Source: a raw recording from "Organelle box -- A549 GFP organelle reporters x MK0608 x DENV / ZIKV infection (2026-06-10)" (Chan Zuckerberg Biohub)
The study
Live A549 human lung adenocarcinoma cells carrying one GFP organelle marker and one mCherry virus reporter are filmed uninfected or infected, with the antiviral MK-0608 (an inhibitor of viral genome replication) or its solvent DMSO. The collection pairs organelle and virus-reporter images across these conditions.

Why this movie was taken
It is one of 16 fields of the Zika virus plus DMSO condition (no antiviral); fields may overlap and are not independent replicates. Top left: GFP-TOMM20, mitochondrial outer membrane. Top right: label-free phase, one plane. Bottom left: mCherry pAL17, a ZIKV translocation sensor; from general knowledge, not the record, such sensors are anchored in the ER and move to the nucleus if the viral protease cuts them. Bottom right: merge, GFP green, mCherry magenta. Spinning-disk confocal, 0.352 µm per pixel. Four frames, at 0, 6, 12 and 18 h after the first; filming began a few hours after virus addition, exact delay and dose not given. GFP is a maximum projection that may miss part of the cells' depth. Contrast is fixed, gamma 0.7, and bright parts can saturate. Bleaching, drift and focus are uncorrected; cells can move, divide or detach unseen between frames.

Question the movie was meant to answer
Do the sensor's location, the mitochondria and the cells' appearance change over 18 h in this virus-exposed, vehicle-treated field, and if so, when and in which cells?

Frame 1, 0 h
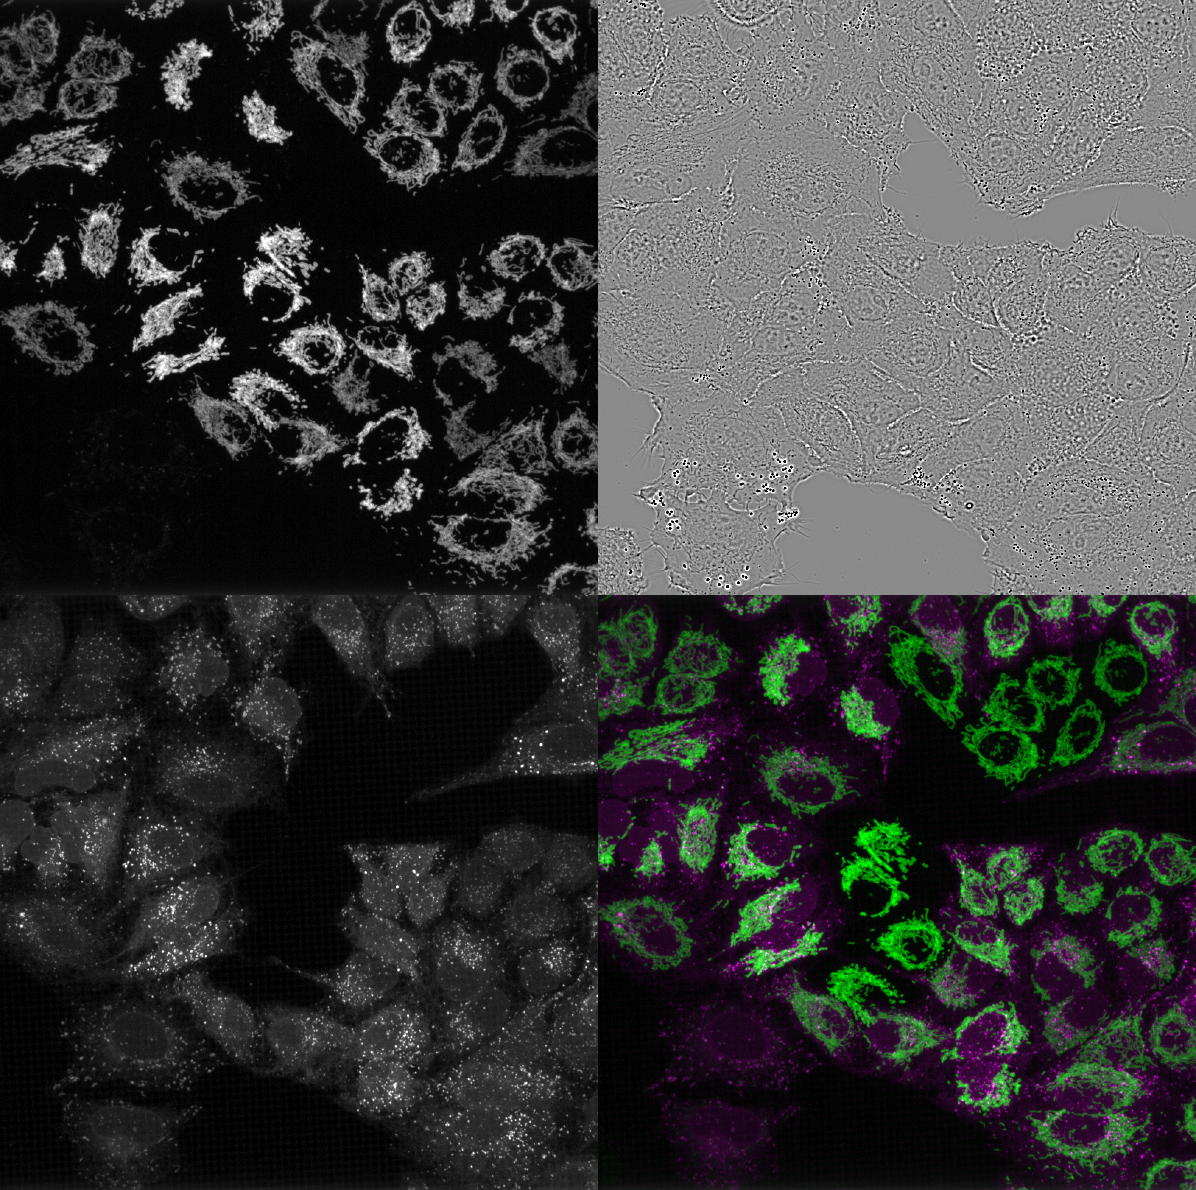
These A549 cells form a lung-epithelial sheet with open gaps, and each cell is a potential Zika host. In other work, the virus enters by endocytosis, its RNA is translated at the ER, and the viral protease NS2B-NS3 cuts the polyprotein while replication remodels ER membranes. The pAL17 sensor should report that protease by moving from the ER to the nucleus. TOMM20 shows whether mitochondria keep their network, fragment or collapse as infection proceeds. With only DMSO present, nothing should restrain replication.

At this point the cells look healthy and well spread, with thin protrusions at the gap edges. Most mitochondria are threads wrapped around the nucleus; in some cells they are shorter or gathered to one side, so the population already varies before any later change. The sensor lies through the cytoplasm with bright puncta, probably aggregates or lysosomal mCherry. Several nuclei show as smooth, modestly labelled discs, but none stands out as strongly sensor-filled. That faint signal could be early cleavage, baseline leakage or out-of-focus cytoplasm.

Expression is uneven: a group near the upper gap and several central cells carry TOMM20 with almost no sensor, so they cannot report infection, while two sensor-positive cells beside the lower gap have barely detectable TOMM20 and, nearby, highly refractile granules.

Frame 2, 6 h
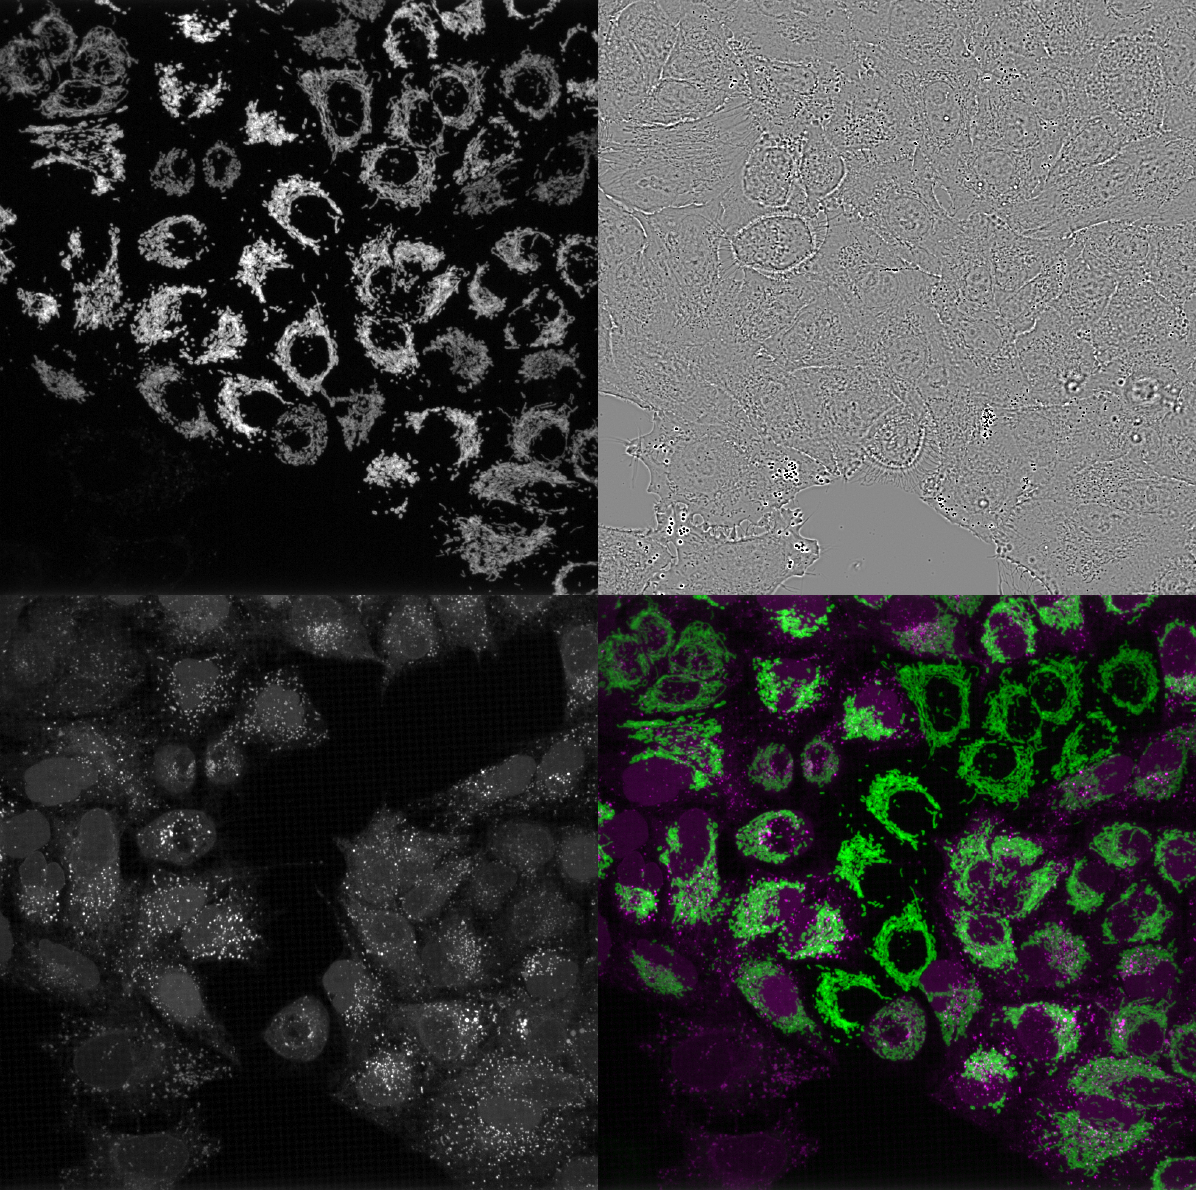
The sensor may be starting to shift toward the nucleus in some cells, as expected if NS2B-NS3 is now being made and cutting it. Along the left side, near the centre and at the right, several nuclei stand out as smooth ovals brighter than their cytoplasm and brighter than the same nuclei were at the start, while other sensor-positive cells look much as before. That mosaic fits unsynchronised infection, but the step is small: uninfected fields of this experiment also contain a few nuclei that outshine their cytoplasm, so leakage or nuclear thickness can still explain part of it.

Mitochondria have shortened in many left and central cells, from threads to rods and dots, often gathered on one side of the nucleus. Fission probably outpaces fusion, but some sensor-negative cells show it too, and one-sided caps also occur in uninfected cells, so infection, crowding or imaging stress could each be responsible; the group at upper right largely keeps its threads.

The sheet still behaves vigorously: cells have closed the upper gap, and a small pair with matching dim TOMM20, where one similar cell lay, is probably new daughters. Two other cells have rounded up, most likely for mitosis: retraction fibres still tether them to their old footprint, and a central zone excludes the sensor, as condensed chromosomes would.

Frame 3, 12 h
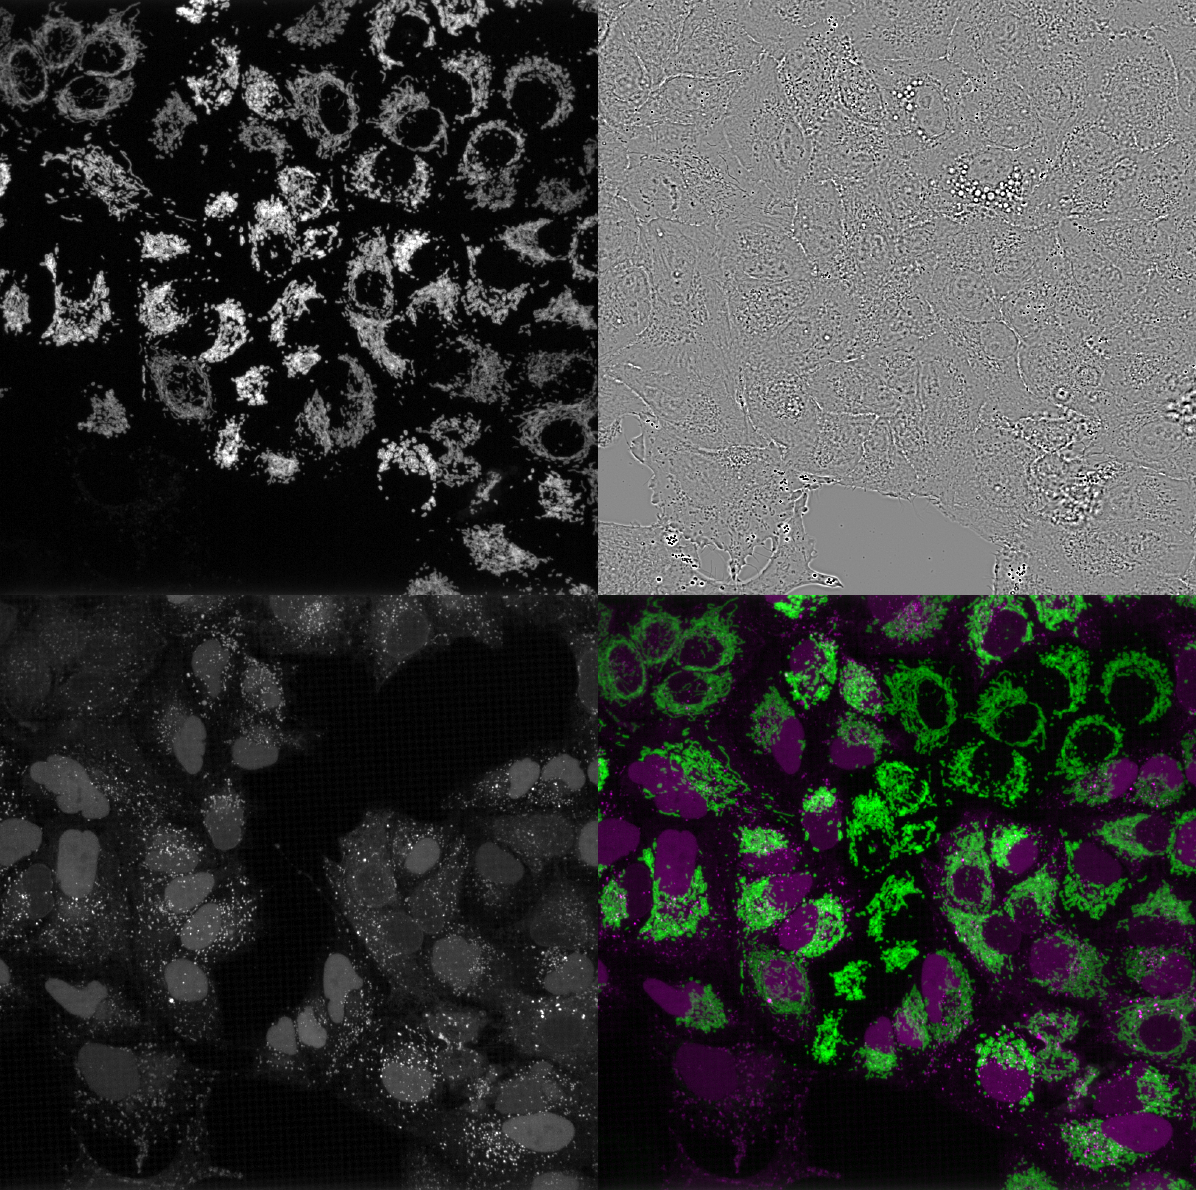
Viral protease activity has probably spread through much of the sheet: pAL17 now fills many nuclei on the left, near the centre and at the right, about twice as many as at 6 h, and the cytoplasm around them has dimmed. Uninfected fields of this experiment never show this, and one field given MK-0608 barely does at this time, so cleavage that depends on viral replication is much more convincing than leakage. Response remains mosaic: the upper-left group keeps threadlike mitochondria and no clear nuclear sensor, and several cells right of centre still hold it mainly in the cytoplasm. Both daughters of the upper pair have filled nuclei.

Many responding cells gather short mitochondria into a cap or crescent beside the nucleus; remodelled ER could displace them, though uninfected A549 cells form such caps too. One near the lower gap has swollen, rounded mitochondria around a sensor-filled nucleus, but they were already short and swollen at earlier times, so this need not come from the sensor shift. Several filled nuclei on the left and at the lower gap are lobed or indented. Sensor-negative central cells have also fragmented; they could be infected but unable to report it.

Damage is now visible. A sensor-negative cell at upper right is packed with large refractile vesicles, absent at 6 h, among mitochondria broken into dots, and a neighbour holds fewer. They resemble the ER-derived vacuoles reported in Zika-infected cells (PMC9555206), but similar vesicles fill a cell in the MK-0608 field from its first frame, so they are not specific to strong infection. A cell at lower right looks crumpled and vesiculated, its TOMM20 condensed to a streak, and is probably dying.

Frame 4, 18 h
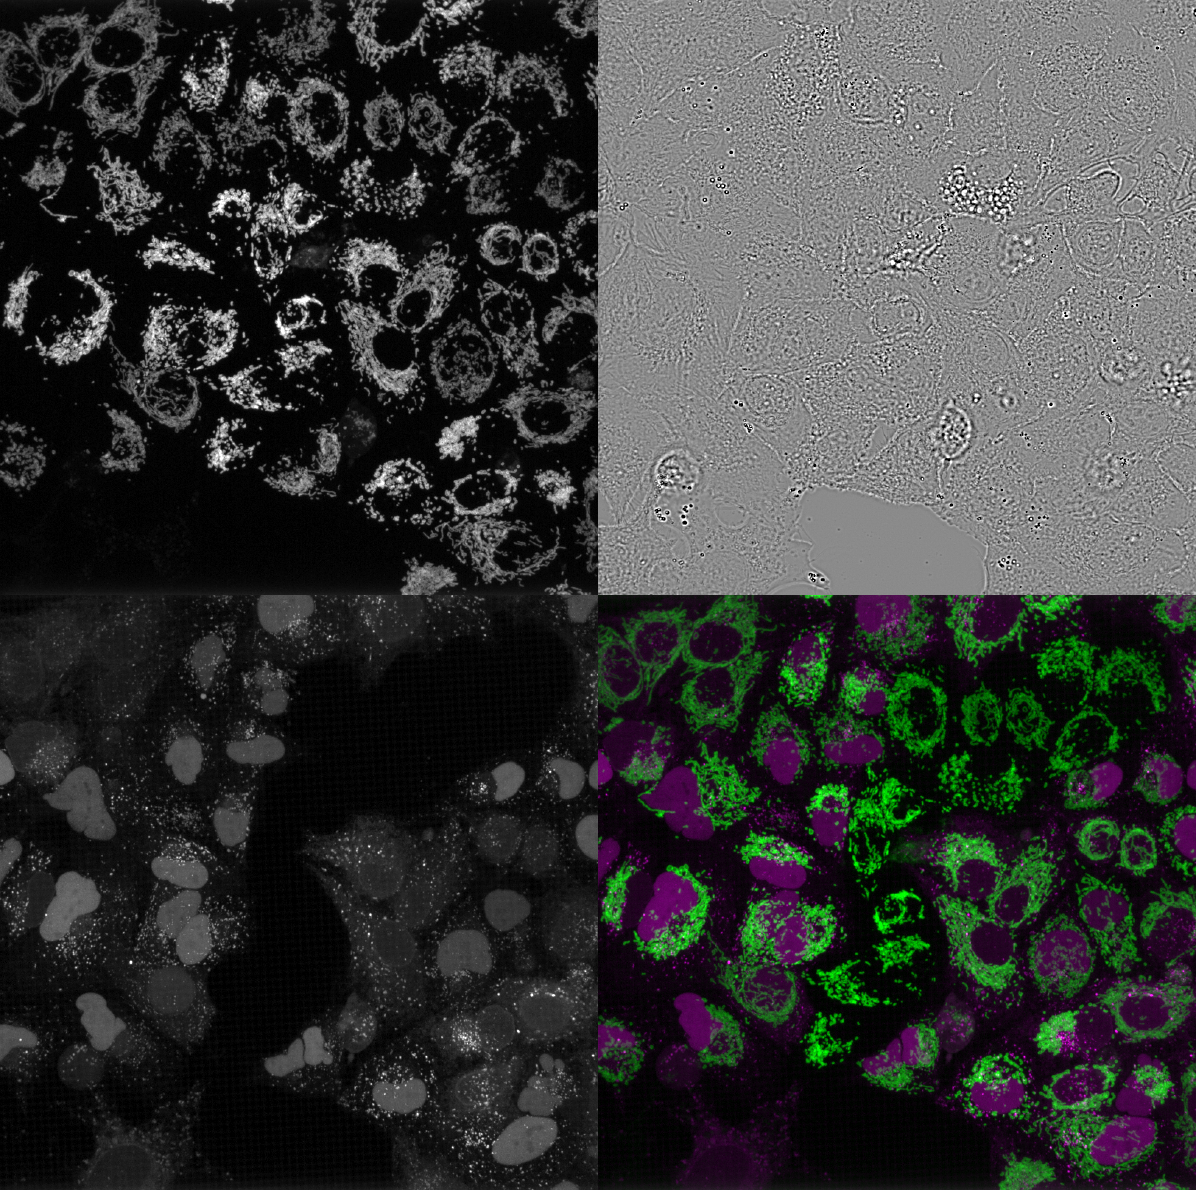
The response has deepened in cells already responding more than it has spread: about as many nuclei are clearly filled as at 12 h, but they are roughly a fifth brighter and their cytoplasm is dimmer, as expected if protease keeps releasing sensor. One cell goes the other way: the filled nucleus above the lower gap, at its left end, has lost about half its signal, so the shift is not one-way in every cell. Lobing, already present in several nuclei, has extended: a round one by the lower gap is now kidney-shaped, and small sensor-filled bodies lie beside a lobed nucleus at lower right, perhaps blebs or micronuclei. Enlarged ER replication compartments could be indenting nuclei, though this sensor cannot show that. The upper-left group and several cells right of centre still lack clear nuclear sensor and keep threads, so they may be uninfected or at an earlier stage.

Mitochondrial shape does not simply follow the sensor: the dimming cell has kept the long threads it already had when its nucleus was full, an upper-left responder has a threadlike network, and several tight caps have loosened. Shortening is therefore probably partly reversible.

The vesicle-filled sensor-negative cell survives, its mitochondria still scattered dots. Rounded, granular bodies are more numerous. One beside the lower gap has faint, diffuse TOMM20 and is probably a dying cell; another, at lower left, lies where a TOMM20-poor sensor cell had been spread and holds the sensor throughout, so that cell has probably rounded up to die. The crumpled cell has shrunk to a faint granular remnant or detached. Meanwhile, matched small pairs at upper right and right suggest recent divisions, and the lower-left gap has closed. Death and growth coexist, and nothing here assigns either to Zika.

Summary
Zika virus replicates on ER membranes, where its protease NS2B-NS3 cuts the viral polyprotein. The pAL17 sensor probably reports this by moving to the nucleus when cut, as a similar ER-anchored reporter does in dengue-infected cells from about 8 h after infection (PMC9640912). At 0 h the A549 cells held it mainly as diffuse cytoplasmic signal and puncta, with modest nuclear signal, and most kept threadlike mitochondria. By 6 h a few nuclei outshone their cytoplasm, barely more than in uninfected fields; by 12 h about twice as many did, and strongly, and by 18 h about the same number had deepened their response while one had dimmed by half. Such staggered accumulation fits unsynchronised infection without an antiviral. Meanwhile many cells shortened their mitochondria and gathered them beside the nucleus at 6-12 h, but some responders had threads or looser caps at 12-18 h, so the network probably rebalances fission and fusion. The sheet kept growing: it closed the upper gap by 6 h and the lower-left gap by 18 h, with two cells in probable mitosis at 6 h and probable daughter pairs. A vesicle-filled cell and a crumpled cell appeared at 12 h, and rounded, granular bodies were commoner at 18 h.

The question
The movie answers partly. Sensor relocation is clear: it is tentative at 6 h, obvious at 12 h and persists at 18 h, mainly in left, central and right-hand cells. The upper-left group and several cells right of centre lack a strong nuclear shift. A second field of this well behaves alike, two uninfected DMSO fields show no such rise, and one MK-0608 field shows only a few filled nuclei, mostly at 18 h; relocation therefore most likely reports Zika protease made by replicating virus. These are few fields, not independent replicates. Mitochondria change from 6 h but do not track the sensor: sensor-negative cells fragment too, and some responders keep or regain threads. A crude field-wide measure of mitochondrial length falls slightly in both Zika-DMSO fields and stays nearly flat in the other three, but it separates visibly different cells only weakly, and caps beside the nucleus occur in uninfected cells as well. Appearance worsens in a minority at 12-18 h while most cells stay attached; this damage cannot be assigned to Zika. Cells with little sensor cannot report infection, and six-hour gaps hide event order.

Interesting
Several sensor-filled nuclei are lobed or kidney-shaped by 12 h, and more by 18 h; a few nuclei on the left were already bean-shaped or two-lobed at 0-6 h, so infection need not have started it. Replication compartments or rearranged cytoskeleton could be deepening the folds. The shapes are clear, the cause a guess; lamin, ER and dsRNA staining with matched uninfected controls would test it.

Beside the lower gap, a cell rounded for probable mitosis at 6 h is followed at 12 and 18 h by two closely packed, sensor-filled nuclei. At 12 h each has its own cap of mitochondria and a boundary runs between them, so adjacent daughters are likelier than failed division. If so, cells can divide and then, or meanwhile, accumulate cleaved sensor. Continuity is uncertain; imaging every few minutes with histone and membrane markers would tell.

One sensor-negative cell fills with refractile vesicles by 12 h and survives to 18 h, with scattered, dotlike mitochondria at both times. They could be ER-derived vacuoles, as in Zika-induced paraptosis-like death (PMC9555206), or lipid droplets. Similar vesicles are present in an MK-0608 field from the first frame, which weakens a link to strong infection. Vesiculation is clear, its identity and infection status unknown; lipid dye, an ER marker and viral antigen staining would separate these.

